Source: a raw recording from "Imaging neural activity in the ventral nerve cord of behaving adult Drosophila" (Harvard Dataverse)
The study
The authors open the dorsal thorax of adult flies to image the nerve cord or neck connective by two-photon microscopy while the tethered animal moves its legs on an air-supported ball.

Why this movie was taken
One whole trial of many, collected to assess the functional properties of the DNa01 descending neuron pair (split-GAL4 SS00731). No control group. Left: x-z cross-section of the neck connective; cyan GCaMP6s (calcium), red tdTomato (activity-independent), white both. Cyan rising relative to red reports calcium; shared shifts or changes suggest tissue motion. Spots are not individually identified and may include other axons; fly left/right is unrecorded. 0.145 µm/px horizontally; vertical is depth, scale unknown, spots elongated by optics. Means of 2 scans, smoothed, fixed contrast, no added motion correction. Right: infrared side view, one snapshot per frame (steps and walking direction unresolved); yellow is a computed tint marking pixels that moved during that frame; black where video is missing (covers 0.7-235.5 s). 325 frames, 0.727 s apart, 0-235.5 s. Behaviour is spontaneous apart from air puffs at 29.5, 32.3 and 33.8 s.

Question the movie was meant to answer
Does calcium in DNa01 axons change over the trial, alike or differently between axons, and is any change related to the fly's behaviour?

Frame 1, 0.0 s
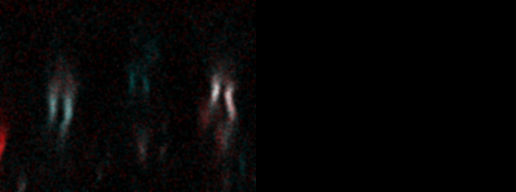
The axons crossing this section of the neck connective carry commands from brain neurons down to the ventral nerve cord, where motor circuits drive the legs. DNa01 is one left-right pair of descending neurons, and in other work its activity, particularly the difference between the two sides, has been linked to turning during walking. Spikes open voltage-gated calcium channels, and the calcium that enters brightens GCaMP6s within a fraction of a second and clears over a second or more, so the axons report a smoothed version of firing. The co-expressed tdTomato shows whether an axon has merely moved or changed focus. The trial asks whether calcium changes together or separately across axons as the fly moves spontaneously and is puffed with air.

At the start, two lateral groups of axon profiles, each a pair of depth-stretched streaks, flank a dim, GCaMP-dominated central pair. Two streaks per side exceed one DNa01 axon per side, so other axons or optical doubling probably contribute. GCaMP is stronger relative to tdTomato in one lateral group than in the other, but a single frame cannot separate higher calcium from unequal expression, so this is only a starting reference. Video of the fly has not begun, so its behaviour is unknown.

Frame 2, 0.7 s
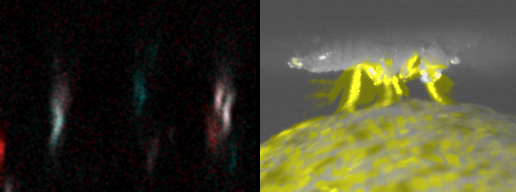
The fly is already active when its video begins: several legs and the ball's surface register movement within this frame, so it is probably walking, though steps and direction cannot be resolved. Leg and thoracic muscle contractions probably tug on the neck connective, because axon profiles on both sides and in the centre have shifted deeper together, in tdTomato as well as GCaMP.

This changes the reading of the paired streaks. One lateral group and the central pair have each merged into a single streak, and the other lateral pair has drawn closer together. The similar spacing of those pairs at 0.0 s is best explained by the tissue moving between the two averaged scans, so my earlier suggestion of extra axons is weakened: each side may hold just one main axon.

GCaMP remains stronger relative to tdTomato in the same lateral group, and neither side shows a convincing calcium change beyond this displacement. Without a resting period, activity cannot yet be tied to the movement.

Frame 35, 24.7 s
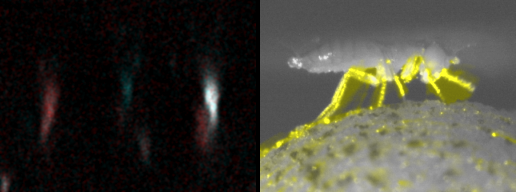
The two lateral axon groups have swapped calcium balance, which points to the left and right descending pathways changing activity in opposite directions. By 4.4 s the group that began richer in GCaMP had lost most of that signal while its tdTomato stayed visible, and the opposite main axon had brightened in GCaMP. Displacement alone would not readily explain this, nor would a fixed expression difference, the alternative left open at the start.

The asymmetry then persists except for one short exchange. The dimmed side regains GCaMP from 12.4 s, and by 13.8 s the bright axon has also dimmed, so the two are briefly about even. The original imbalance is back by 16.0 s. The fly is nearly still for only one frame, 13.1 s, in the middle of this, and moves on both sides of it, so a pause alone is a poor explanation. In other work the DNa01 copy on the side of the turn is the more active one (PMC12778575), so a turning bias is possible but cannot be seen from the side. No puff has occurred, so the changes are spontaneous.

Now the legs move over a nearly still ball and the asymmetry is strong, but GCaMP6s clears too slowly for so short a lull to test it. The central profile stays GCaMP-dominated. A persistent tdTomato-rich streak beside the brighter axon weakens my one-axon-per-side suggestion.

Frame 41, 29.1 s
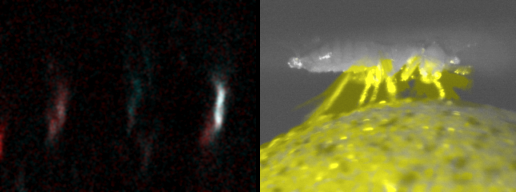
The fly returns to vigorous leg movement that turns the ball, probably walking, after only a momentary lull, and the calcium imbalance between its lateral axons barely changes. The ball is still turning at 24.0 s, slows at 24.7 s, moves broadly again at 25.4 s and strongly from 26.2 s. Through this lull and recovery one main axon stays rich in GCaMP, while the opposite one remains dominated by tdTomato without a convincing calcium rise. A lull this short gives GCaMP6s little time to clear, so it does not show how these axons respond when walking starts. Lasting asymmetric descending drive is possible, perhaps with a turning bias, but the turn remains unseen.

The bright axon splits at 25.4 and 26.9 s and rejoins each time, which fits the connective moving between averaged scans better than separate axons firing. By 29.1 s all three profiles have slid sideways together, and a tdTomato-rich structure has entered at the edge. This movement largely precedes the first puff at 29.5 s, so any puff response must be judged against an already active fly.

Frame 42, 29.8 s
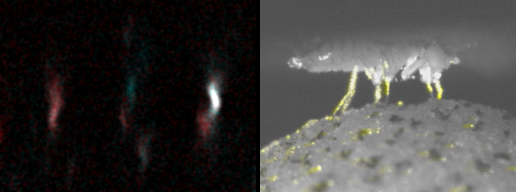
The fly abruptly stops its vigorous leg movement around the first air puff (29.5 s). The legs now stand on a nearly still ball with only slight residual motion, so it has probably paused walking. Flies can pause or startle when puffed, but spontaneous walking also stops in bouts, and a single coincidence cannot separate these.

The descending calcium imbalance is still present in this first frame of the stop. One lateral axon stays rich in GCaMP and the opposite one remains tdTomato-dominated, much as during movement. GCaMP6s clears over seconds, however, so a sudden fall in firing would not show yet, and this moment cannot tell whether the imbalance depends on walking.

The bright axon has become more compact and the profiles have shifted slightly. Less tugging on the connective as the legs settle would probably explain this, since it stays bright in both fluorophores, so it is not a convincing puff-evoked calcium rise.

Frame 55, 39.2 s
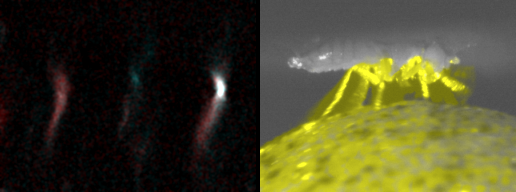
The GCaMP-rich lateral axon loses calcium while the fly stands still and regains it when vigorous leg and ball movement resumes, so its activity does appear to follow movement state here. By 31.3 s its GCaMP has dropped relative to tdTomato. The legs and ball move briefly at 32.0 s, around the second puff (32.3 s), leaving the legs in a new stance, and the axon is slightly higher at 32.7 s. It is low again by 34.9 s, at about half its level before the stop. Because tdTomato stays bright, the loss is not simply defocus. The gradual fall after an abrupt stop is what slow calcium clearance would give.

The opposite axon, already tdTomato-dominated, also loses about half of its remaining GCaMP during the stop, so both sides quieten. When movement restarts at 35.6 s, the first axon recovers from 36.3 s and is strong by 37.1 s, whereas its opposite stays low until a slight rise at 39.2 s. Movement may therefore gate a drive that is at first one-sided.

The fly is still nearly motionless at 34.9 s, about a second after the last puff (33.8 s), so the puffs may have promoted the later bout, but spontaneous walking is equally possible.

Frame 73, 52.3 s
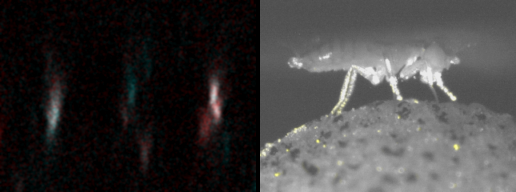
The two lateral axons change calcium separately during movement, so the descending drive is not locked to one side. The formerly tdTomato-dominated axon gains GCaMP by 41.4 s, and from 42.2 s the balance has reversed. The two are nearly even around 45 s, and the reversal is strongest at 47.3-48.0 s, when the first axon is GCaMP-rich and its partner has lost GCaMP but keeps strong tdTomato, which argues against simple defocus. The partner recovers by 50.9 s. My idea at 39.2 s of a one-sided drive is therefore weakened.

The legs and ball move vigorously for most of this, so a change in turning is a plausible but unseen cause of the first reversal. Around 47.3 s, however, the ball slows while a foreleg is lifted before the head and all profiles shift shallower together. The partner's dip there may partly be calcium clearing during this interruption, although the opposite axon keeps its GCaMP. No puff has occurred since 33.8 s.

A faint GCaMP-only profile lies just deep and lateral to the partner from about 41.4 s. It brightens as the opposite axon does, so it may be a small axon active with that side rather than tissue merely shifted into the section.

The fly now stands on a still ball. Both axons retain GCaMP, with the imbalance smaller than at 48.0 s, but slow clearance could hide a recent fall in firing.

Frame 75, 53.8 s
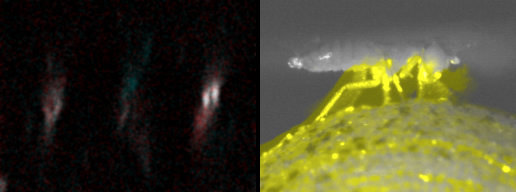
The fly spontaneously resumes vigorous movement, probably walking, and its lateral axons change calcium in opposite directions. At 53.1 s all visible legs and the ball are moving, but the axon that lost GCaMP at 48.0 s is still relatively tdTomato-rich. By 53.8 s it has gained GCaMP and is nearly balanced in its brightest part, while the opposite axon has lost GCaMP relative to tdTomato, so the balance crosses over. The gain probably reflects renewed firing at the restart. The loss was already under way at the stop at 52.3 s and simply continues, as expected if calcium is clearing after earlier activity. This fits one-sided recruitment at movement onset, as at 36.3 s, but the turn remains unseen and one restart cannot establish a cause.

Both lateral profiles and the central one double with similar spacing at 53.1 s, and the lateral pairs remain doubled at 53.8 s. The connective probably jumps between averaged scans as the legs pull on it, so these are not new axons. Such motion would spread both fluorophores, and does not easily explain opposite changes in their balance, although a focus shift may contribute.

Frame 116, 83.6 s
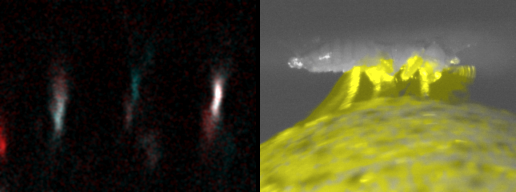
The two lateral axons trade calcium repeatedly during what looks like sustained walking, so their activity keeps changing separately without the fly visibly stopping. The axon that was nearly balanced at 53.8 s is GCaMP-rich through most of the bout, but its opposite catches up or overtakes it every five to ten seconds: around 56-57 s, 62 s, 69-70 s and most strongly at 77-80 s. At 64.0 and 68.3 s both carry GCaMP, so they are not strictly reciprocal. At 78.5-79.2 s the balance has clearly flipped: the first axon has lost GCaMP but keeps tdTomato, and its opposite is GCaMP-rich. The first regains GCaMP by 82 s and is nearly balanced at 83.6 s, while the other keeps GCaMP mainly in its deeper part.

Legs and ball move vigorously throughout, and the smear of the ball markings varies from snapshot to snapshot without following the exchanges, so neither movement itself nor obvious speed explains them. Changing turns could drive the alternation, since DNa01 copies on the two sides predict turns in opposite directions (PMC12778575), but the turns remain unseen.

The tdTomato-rich streak beside the first axon does not follow its GCaMP rise, so it is probably a separate structure. A tdTomato-rich structure reappearing at the edge shows that the connective still shifts.

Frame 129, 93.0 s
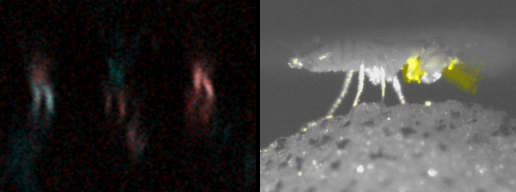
The fly stops walking, and both lateral axons begin to lose calcium, most visibly the one beside the tdTomato-rich streak. From 83.6 to 91.6 s the legs keep moving and both axons carry GCaMP. The streak-side axon's balance wavers, dipping at 84-85 s and recovering by 86.5 s, while its opposite is often the richer of the two.

By 93.0 s the other visible legs stand on a still ball while a foreleg moves in front of the head, probably grooming. The streak-side axon has been falling since 91.6 s, as the ball slowed, and is now tdTomato-dominated. Its opposite has only just begun to fall from a higher level, so it still shows GCaMP in its deeper part. Firing has probably dropped on both sides, as at the stop near 31 s, slightly later in the opposite axon. The streak-side axon also lost GCaMP during movement at 78.5 s, so walking may support its activity without being sufficient.

Lateral and lower central profiles double with similar spacing, and all profiles have shifted shallower together. This fits foreleg or postural movement tugging the connective, and a focus change may exaggerate the fall.

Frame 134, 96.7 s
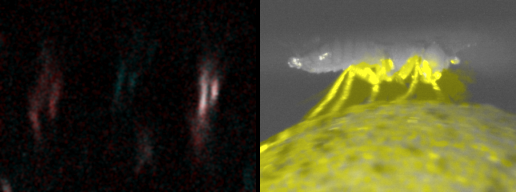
The fly moves from standing to vigorous leg and ball movement, probably walking, and calcium rises in only one lateral axon. The foreleg comes down to the ball by 93.8 s and the fly is motionless at 94.5 s. While it stands, both axons keep losing GCaMP at a similar rate, with a time constant of about three seconds. The axon that stood higher at the stop therefore becomes tdTomato-dominated last, by 95.2 s. This fits firing having dropped on both sides within about a second, followed by the same slow calcium clearance.

The hind legs and ball begin to move at 95.2 s. The axon beside the tdTomato-rich streak gains GCaMP from 95.9 s and is nearly balanced now, while its opposite stays low. The same axon rose at the restarts near 36 and 53 s, which strengthens the link to movement onset. The reporter's lag hides whether its firing leads or follows the legs, and any turn is unseen.

The lateral and central profiles double again as the connective moves, but that does not explain a one-sided GCaMP gain.

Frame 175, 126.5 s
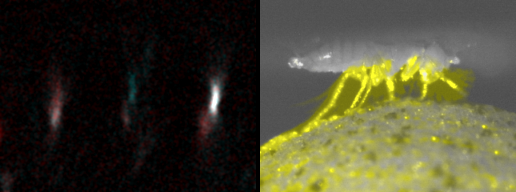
The axon beside the tdTomato-rich streak stays strongly recruited through much of this active period, but twice trades calcium with its opposite. It goes from nearly balanced to GCaMP-rich by 101.8 s and stays so to about 109 s, while the opposite axon remains tdTomato-dominated. The opposite then gains GCaMP from 109.8 s and is slightly the richer at 113.4-114.1 s, mainly in its deeper part, as the first axon dips. The first leads again by 114.9 s and is strong at 119 s. A second exchange peaks at 121.4 s, when the first is relatively tdTomato-rich and its opposite GCaMP-rich. By 124 s the original imbalance has returned, and it holds at 126.5 s.

The legs move vigorously during both balances, so this supports separate control of the two sides rather than a shared walking signal. Brief turns could cause the exchanges, but they remain unseen. The streak-side axon doubles at 114.1 s and both lateral profiles at 121.4 s, so the connective is moving and a focus shift may exaggerate the flips, though displacement alone does not easily explain opposite changes in balance.

The ball markings are sharp at 106.8 s and now, perhaps between steps, and the first axon is GCaMP-rich both times, so momentary ball speed does not obviously set its calcium.

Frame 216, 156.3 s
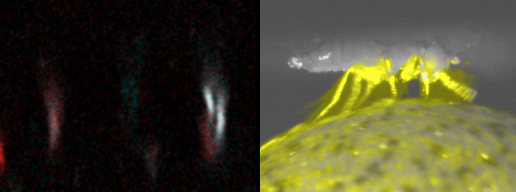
The axon opposite the tdTomato-rich streak joins in repeatedly during this walking bout and then drops out, while its partner stays recruited. The opposite axon gains GCaMP from 130.1 s and then comes and goes in its deeper part, with peaks at about 130, 136, 141 and 146 s and partial falls between them. It matches or slightly exceeds its partner at each peak. It is tdTomato-dominated again from about 149 s and remains so. Its partner keeps strong GCaMP throughout, dipping slightly at those peaks and clearly higher by 151.2 s. This is therefore overlap with a balance that shifts every five seconds or so, and probably reflects separately controlled firing on each side, carried in several short bursts of drive rather than one long one.

The smear of the ball markings varies between snapshots without matching these peaks, so there is no sign that walking speed recruits the opposite axon. A series of unseen turns is a likelier possibility.

The partner's two streaks now both carry GCaMP and tdTomato, which fits one axon displaced between scans, although the opposite axon is not clearly doubled.

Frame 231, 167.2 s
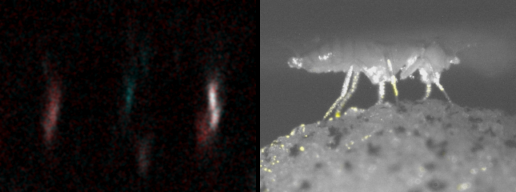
The fly ends a sustained walking bout and stands still, and both lateral axons are lower in GCaMP relative to tdTomato than just before. During the bout they again shift separately. The axon beside the tdTomato-rich streak dips slightly in balance at 159.9-161.4 s, when its opposite gains GCaMP in its deeper part. By 163.5 s the opposite has largely lost that gain and the first is recovering, becoming GCaMP-rich by 165.7 s. Legs and ball move vigorously throughout, so this brief exchange probably reflects changing drive to each side, perhaps with an unseen turn.

By 167.2 s the ball is nearly still and only a middle leg clearly moves. The first axon keeps substantial GCaMP, while its opposite is tdTomato-dominated. Firing may have dropped with the stop, as at earlier stops, but slow calcium clearance means the remaining signal need not be continuing activity.

Both lateral axons double at 158.5 s and are single now, which strengthens the displacement explanation I left uncertain at 156.3 s. The deeper tdTomato-rich streak persists, so it is probably separate.

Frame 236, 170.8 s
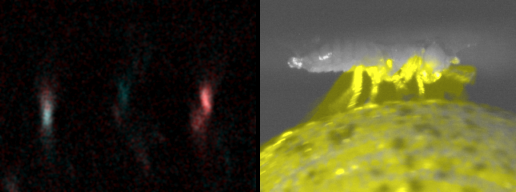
The fly restarts walking and recruits the lateral axon opposite the one seen at earlier restarts, so movement onset is not tied to one side. While the fly stands, the axon beside the tdTomato-rich streak loses GCaMP step by step from 167.2 to 169.4 s but keeps strong tdTomato, which fits reduced firing with slow calcium clearance and shows that its signal at the stop was largely not sustained.

Legs and ball begin to move at 169.4 s, with both axons still tdTomato-dominated. By 170.1 s, as the ball turns vigorously, the opposite axon has gained GCaMP in its deeper part, and it is GCaMP-rich there at 170.8 s. Its partner stays low. My link at 96.7 s between the partner and movement onset was therefore too general. The recruited side may depend on the coming turn, which remains unseen.

The profiles shift, and the partner briefly doubles at 170.1 s, but displacement does not readily explain a one-sided GCaMP gain. Reporter lag hides whether firing preceded the legs.

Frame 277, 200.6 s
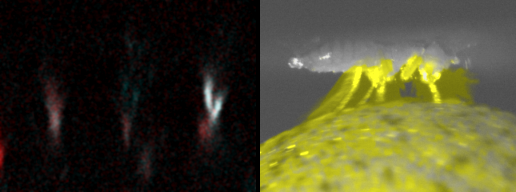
After the restart, drive probably passes from the axon recruited first to its partner, which then stays recruited through the rest of this apparently continuous walking. The axon beside the tdTomato-rich streak regains GCaMP by 173.0 s. Its opposite, which peaked at 171.6 s, peaks again at 175-176 s in its deeper part, when the streak-side axon dips slightly, so the two overlap for several seconds. By 181.0 s the opposite is tdTomato-dominated, whereas the partner is GCaMP-rich and stays at a nearly constant high level through now. The opposite axon's strong recruitment therefore belonged to the start of the bout, perhaps to initial turns, which remain unseen. It regains some GCaMP around 195-200 s, strongest near 197.7 s, but its partner stays richer, so this is a weak joint activation rather than an exchange.

Legs and ball move vigorously throughout. The ball markings are sharp in some frames and smeared in others while the imbalance persists, so momentary ball speed again does not set it.

The partner doubles repeatedly, now as a V, and is single at 190.4 and 195.5 s, as expected if the connective shifts between scans. The neighbouring streak stays tdTomato-rich throughout the rise, strengthening the view that it is a separate structure.

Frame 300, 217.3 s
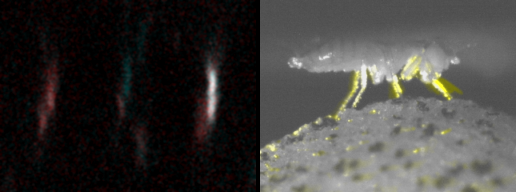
During the last stretch of this walking bout, the axon opposite the tdTomato-rich streak is briefly recruited and its partner's calcium dips, probably a short transfer of descending drive between sides. The opposite axon begins gaining GCaMP in its deeper part by about 206 s, overtakes its partner at 207.2 s and peaks at 207.9 s, when its partner has lost about a third of its GCaMP relative to tdTomato. The partner is already recovering at 209.3 s, and by 211.5 s the opposite has largely lost the gain. The whole exchange lasts about five seconds. A brief turn is possible but unseen. Legs and ball move vigorously both during the exchange and after it reverses, so vigour of walking does not explain it.

These gains recur in the deeper part while the shallower part stays tdTomato-rich, so the responding axon may overlap a separate, less active structure there.

The fly slows from 215.9 s, and by 217.3 s it has all but stopped, with slight leg motion on a nearly still ball. The partner still carries strong GCaMP, but slow clearance means this may be calcium left from walking, as at 167.2 s.

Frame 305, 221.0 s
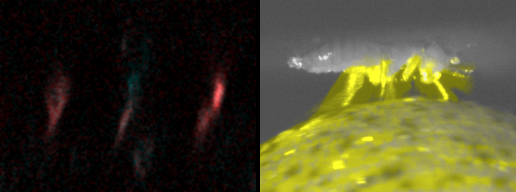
The standing fly lets calcium clear from its recruited lateral axon, then restarts vigorous movement, probably walking, before either lateral axon shows a convincing rise. From 218.1 to 220.2 s the legs hold one stance on a still ball, and the axon beside the tdTomato-rich streak loses GCaMP step by step while its tdTomato stays strong. This supports the suggestion at 217.3 s that its signal was largely left over from walking: firing probably fell near the stop, and calcium then cleared over two to three seconds. The central profile keeps its GCaMP, so a general loss of detection is unlikely.

At 221.0 s all visible legs and the ball move, with no puff, yet both lateral axons remain tdTomato-dominated, as at 169.4 s. Recruitment may follow movement onset, or GCaMP6s may lag firing that has already begun. The lateral and central profiles change shape and tilt as movement begins, probably because the legs tug the connective again.

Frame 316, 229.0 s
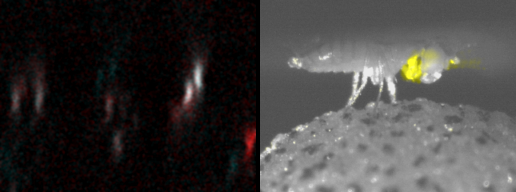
Restarted walking recruits the lateral axons in turn and then together. The axon opposite the tdTomato-rich streak shows a small GCaMP gain at 221.7-222.4 s that soon fades. The streak-side axon rises slightly at 221.7 s, clearly by 222.4 s, and is strongly GCaMP-rich by 223.9 s. Its rise starts within about a second and a half of visible movement and takes roughly another second and a half to fill, only a little slower than at the restart near 95-97 s. GCaMP6s builds up gradually under sustained firing, so this climb need not mean that firing itself began late, and the delay raised at 221.0 s remains compatible with reporter lag.

The opposite axon gains GCaMP strongly in its deeper part at 225.3 s, when the streak-side axon dips briefly. Both then carry substantial GCaMP, so a short exchange gives way to overlap. An unseen turn could drive it, as suggested for earlier exchanges.

By 229.0 s the ball is still, the other visible legs stand, and movement is confined to the forelegs and head, probably grooming. All profiles shift sideways together, bringing a tdTomato-rich structure in at the edge, as expected if this posture pulls on the connective. Both axons still carry GCaMP, but after so recent a stop this may be calcium left from walking rather than grooming-related firing.

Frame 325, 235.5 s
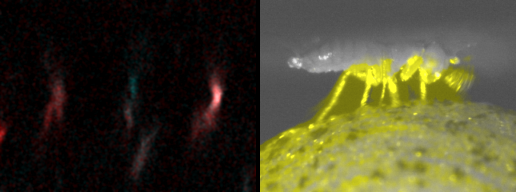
Calcium drains from both lateral axons while the fly finishes its foreleg movement and then stands, so the GCaMP left at 229.0 s was probably carried over from walking rather than driven by grooming. Both axons are already losing GCaMP at 229.7 s, while a foreleg still sweeps before the head. They are tdTomato-dominated by 231.1 s, as the foreleg settles on the ball, and remain so while the fly stands motionless to 234.0 s. The central profile keeps its GCaMP-rich part, which argues against a general loss of detection.

At 235.5 s all visible legs and the ball move vigorously, probably a new walking bout without a puff. The axon beside the tdTomato-rich streak is slightly richer in GCaMP, but its opposite stays low. Recruitment may be starting, but the recording ends too soon to tell. The profiles bend and tilt as the legs probably tug the connective.

Over the trial, both axons lose calcium at rest and vary separately during walking. This suggests drive that depends on movement but is controlled by side; its link to turning remains untested here.

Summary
Descending axons carry brain commands through the neck connective to leg circuits in the nerve cord. GCaMP6s reports a slow, smoothed trace of their firing. The two lateral axons, probably the DNa01 pair, lost calcium at rest and were recruited separately during probable walking. Calcium balance repeatedly shifted between them for a few seconds at a time, for example around 14, 42-50, 78-80, 113-114, 121 and 208 s. Both carried GCaMP at 64-68 and 136.6 s, so they were not strictly reciprocal. The axon beside the tdTomato-rich streak rose at restarts near 36, 53 and 96 s, but its opposite rose first near 170 s. The streak-side axon then stayed recruited from about 173 to 206 s, with its opposite overlapping until about 177 s. After stops near 30, 92, 167, 217 and 229 s calcium fell gradually, with a time constant of roughly three to five seconds in the streak-side axon. Movement also shifted and apparently doubled the profiles, probably because the legs tug the connective.

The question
The movie answers partly. Calcium changes over the trial, often differently between the lateral axons: the streak-side axon is GCaMP-rich at 39.2 s, whereas its opposite is at 170.8 s, both during vigorous movement. While the ball moves, the two GCaMP-to-tdTomato ratios tend to vary inversely (correlation about -0.5). These opposite changes argue against displacement alone, though focus changes may contribute. Calcium relates to movement, since both axons are low during standing at 169.4 and 231.1-234.0 s. Trials from two other flies also show both lateral axons falling at rest, but there the two sides rise and fall mostly together, so the inverse pattern is not universal. Vigorous movement accompanies either balance and does not decide which axon is active; smear of the ball markings, a rough cue to speed, follows neither. In other work DNa01 is a single left-right pair whose activity difference predicts turning (PMC12778575), and it hyperpolarizes when the fly stops (PMC12279373). Turning could therefore explain the differences but cannot be seen here. A puff effect is unresolved, because three puffs coincided with stopping and restarting that also occur spontaneously. The axons' identity is unconfirmed.

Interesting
First, the side recruited at restart differs between bouts. The opposite axon rose within a second of movement near 169.4 s while its partner stayed low, whereas the streak-side axon rose alone near 96 s. Drive may reflect steering rather than a start command. Confidence is moderate for the pattern, low for the cause; faster voltage or calcium imaging with ball tracking, then one-sided activation or silencing, would test it.

Second, calcium drained while a foreleg moved before the head, probably grooming, near 93 and 229 s, at about the same rate as during stops without foreleg movement. These axons may serve walking rather than leg movement generally. Confidence is low to moderate, given two short episodes and leftover walking calcium; many scored grooming bouts begun from rest would test it.

Third, not every profile follows the lateral pair. The central profile kept its GCaMP as the lateral axons dimmed (218-220 and 231-234 s), and may be another neuron with steady activity. A faint GCaMP-only profile beside the streak-side axon instead brightened with the opposite axon, on the far side of the connective (correlation about 0.7, none with its neighbour). It may be a thin axon driven together with that side. The patterns are fairly certain, their meaning is not; single-cell labelling and recording would distinguish these.

